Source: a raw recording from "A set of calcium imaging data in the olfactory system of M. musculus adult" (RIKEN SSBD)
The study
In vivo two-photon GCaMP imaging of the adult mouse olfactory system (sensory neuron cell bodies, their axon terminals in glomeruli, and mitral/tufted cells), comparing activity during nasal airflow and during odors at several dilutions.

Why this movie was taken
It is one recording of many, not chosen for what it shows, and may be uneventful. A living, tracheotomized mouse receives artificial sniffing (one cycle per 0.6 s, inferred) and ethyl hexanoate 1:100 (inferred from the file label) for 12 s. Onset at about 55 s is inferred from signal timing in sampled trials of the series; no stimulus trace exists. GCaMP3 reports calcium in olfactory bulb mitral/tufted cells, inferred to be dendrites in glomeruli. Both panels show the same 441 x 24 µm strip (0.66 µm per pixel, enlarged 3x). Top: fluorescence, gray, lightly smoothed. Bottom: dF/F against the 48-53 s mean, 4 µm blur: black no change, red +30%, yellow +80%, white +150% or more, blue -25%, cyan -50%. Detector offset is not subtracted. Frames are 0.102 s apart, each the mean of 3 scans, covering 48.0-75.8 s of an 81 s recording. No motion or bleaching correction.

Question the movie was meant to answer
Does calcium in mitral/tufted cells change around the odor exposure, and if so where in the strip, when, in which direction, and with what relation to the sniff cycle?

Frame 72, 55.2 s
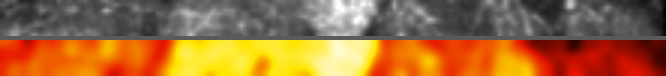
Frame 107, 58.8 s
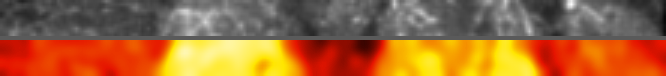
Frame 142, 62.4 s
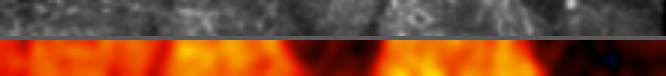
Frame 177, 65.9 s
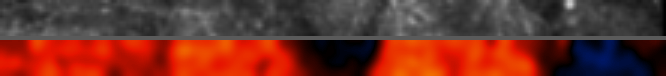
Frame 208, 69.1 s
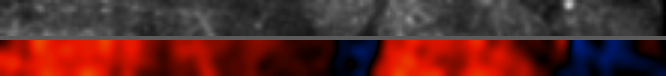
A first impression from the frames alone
One glomerulus builds up over several sniffs, peaks about 2 s late, then finishes early and goes below baseline while odor volleys continue. Seen: this stretch is only weakly raised at 55.2 s, is among the strongest at 56.7-57.5 s, has fallen sharply by 58.3 s, is near baseline by 61.4 s, and is below baseline from 63.1 to 69.1 s. The notes report pulses opposed to the other glomeruli during its decline. A simple delayed copy of the others does not fit, because it starts weakly, peaks late and ends early. Inference: slow recruitment (weaker receptor drive, odor sorption, or lateral excitation) followed by accumulating inhibition from glomeruli that are still active. Its rise partly overlaps the brightest tuft's fall (from about 56.5 s), so release from that tuft's inhibition is a further guess.

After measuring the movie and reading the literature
Late-peaking glomerulus nearly loses its sniff rhythm
In four of four recordings from one mouse, one odor-processing unit of the olfactory bulb responded weakly to the first odor sniff, peaked two to three sniffs later, pulsed out of step with its neighbors as it faded, then stayed quiet for seconds with only a faint sniff rhythm before bouncing back; the cause was not tested.

What is untested comes first. These files hold four trials of one odor at one dilution in one strip of one animal, with no sensory-terminal images, drug, air-only trial or other dilution. The cause of what follows is inference.

What is seen, in 4 of 4 trials and 1 of 6 measured regions: the stretch right of the bright spot rises almost with the other glomeruli, but its first sniff reaches only +0.24 to +0.32. It peaks near +1.3 in sniff three or four, halves by 58.5 s, and lies slightly below baseline until about 69 s. G4 and G5 peak in sniff two, G2 only one or two sniffs before it. The region has the glomerulus's outline, its flanks are not depressed, and movement is small. The gray and colour panels agree, and averaging three scans cannot create an opposed rhythm in one region only.

Before odor it pulses with each sniff, in step with the others. From its peak through its decline it pulses half a cycle out of step. In the dip the rhythm falls from 0.033-0.056 to 0.008-0.018 without overlap, though a faint residue remains. After 70 s it returns larger. The half-cycle shift of that rebound is shared with other glomeruli, so it is not special.

One check went against my first reading. I had said the dip reaches only the level normally seen between sniffs. Measured directly, it goes deeper in 3 of 4 trials. A slow indicator keeps that level above true silence, so loss of drive still suffices, but added inhibition cannot be set aside. I now give sensory adaptation or block about 50% and accumulating inhibition about 35%. For inhibition: the opposed pulses, the depth, and a drug study in which blocking excitatory transmission abolished suppressive responses. Against it: neighbours were strongest while this glomerulus was rising. The brightest tuft collapses similarly but is an imperfect parallel, since its residual rhythm stays in step and one trial does not dip at 64-69 s.

Release from the brightest tuft fails as main cause of the rise: this glomerulus is at half maximum by about 0.7 s, long before that tuft leaves its display ceiling at about 1.5 s. The tuft is clipped, so a small late contribution is not excluded.

Slow build-up and adaptation across sniffs are already reported, with mitral/tufted calcium mostly following glutamate input (PMC8059884). What may be new is the ordered combination in one glomerulus. The probable source paper was not read; its figure label suggests the traces may be plotted.

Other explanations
1) Accumulating inhibition from still-active glomeruli (first reader): about 35% (raised from 25%). For: dip below trough in 3 of 4; antiphase from the peak onward in 4/4, with faint near-antiphase residue; return at 69.8-70.3 s close to the final decline of G4, 68.9-70.0 s; APV+NBQX abolished suppressive mitral/tufted responses in one study. Against: an odor-induced phase shift or block at each odor peak would also give antiphase; neighbours were strongest while G6 was rising. Needs local receptor block: not possible here.
2) Release from the brightest tuft G3 as cause of the rise: about 3%. G6 is at half maximum about 0.7 s after onset and at 90% by 1.3-1.6 s; G3 leaves its ceiling at 1.5-1.6 s and half-falls at about 2.1 s, 4/4. Caveats: G3 is clipped at +150%, and in two trials 90% is reached within 0.1 s of G3 leaving the ceiling. A contribution to the last tenth is not excluded.
3) Mitral/tufted depolarization block or intrinsic silencing: about 10%. For: strong signal then near silence in G3 and G6. Against: G2 is about as bright on the scale and is not silenced (mean 66-72 s +0.21 to +0.23).
4) Drift, bleaching, offset or spill-over: about 2%.

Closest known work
Nearest opened: PMC8059884 (Moran 2021). Same: glomeruli facilitate, adapt or respond biphasically over successive inhalations; higher concentration gives adaptation in sensitive glomeruli and slowly growing responses in weak ones; mitral/tufted calcium follows glutamate. Left as new, in the passages read: the ordered combination in one glomerulus of build-up, half-cycle antiphase, near-loss of its pre-odor rhythm, and rebound.
PMC8578712 (opened). Same: slow dynamics of glutamate input; suppressive calcium responses persisted under GABA-B block and went with APV+NBQX. Differs: no such sequence in the passages read.
PMC11908152 (opened). Same: sensitive mitral/tufted glomeruli give smaller responses at high concentration, modelled by inhibition. Differs: amplitude against concentration, not rapid adaptation.
PMC7198493 (opened). Same: sensory neurons lacking OMP fall silent through depolarization, including under mechanical stimulation. Differs: knockout, not bulb.
PMC4672005 (opened). Same: mitral/tufted responses change abruptly after the first sniff. Differs: electrical recording.
PMC3610170 (opened). Same: glomerular mitral/tufted imaging with sniff-locked signals. Differs: no such glomerulus in the passages read.
Lecoq 2009 (peripheral adaptation at high concentration): seen only in references, not found by search, not read.

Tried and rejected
My own first claim that the dip goes no further than the normal between-sniff trough: rejected, 3 of 4 trials go deeper. Half-cycle shift of the rebound as special to G6: rejected, shared by G2, G3 and G5. Complete loss of rhythm: rejected, a faint residue remains. Release from the brightest tuft as main cause of the rise: rejected on timing. Trial-by-trial coupling to its collapse: not testable, spread about one frame. Dip as bleaching or movement: rejected. Delayed copy of neighbours: rejected. Spill-over as source of antiphase: rejected. G3's true peak: not measurable, clipped. Source paper search: not found.

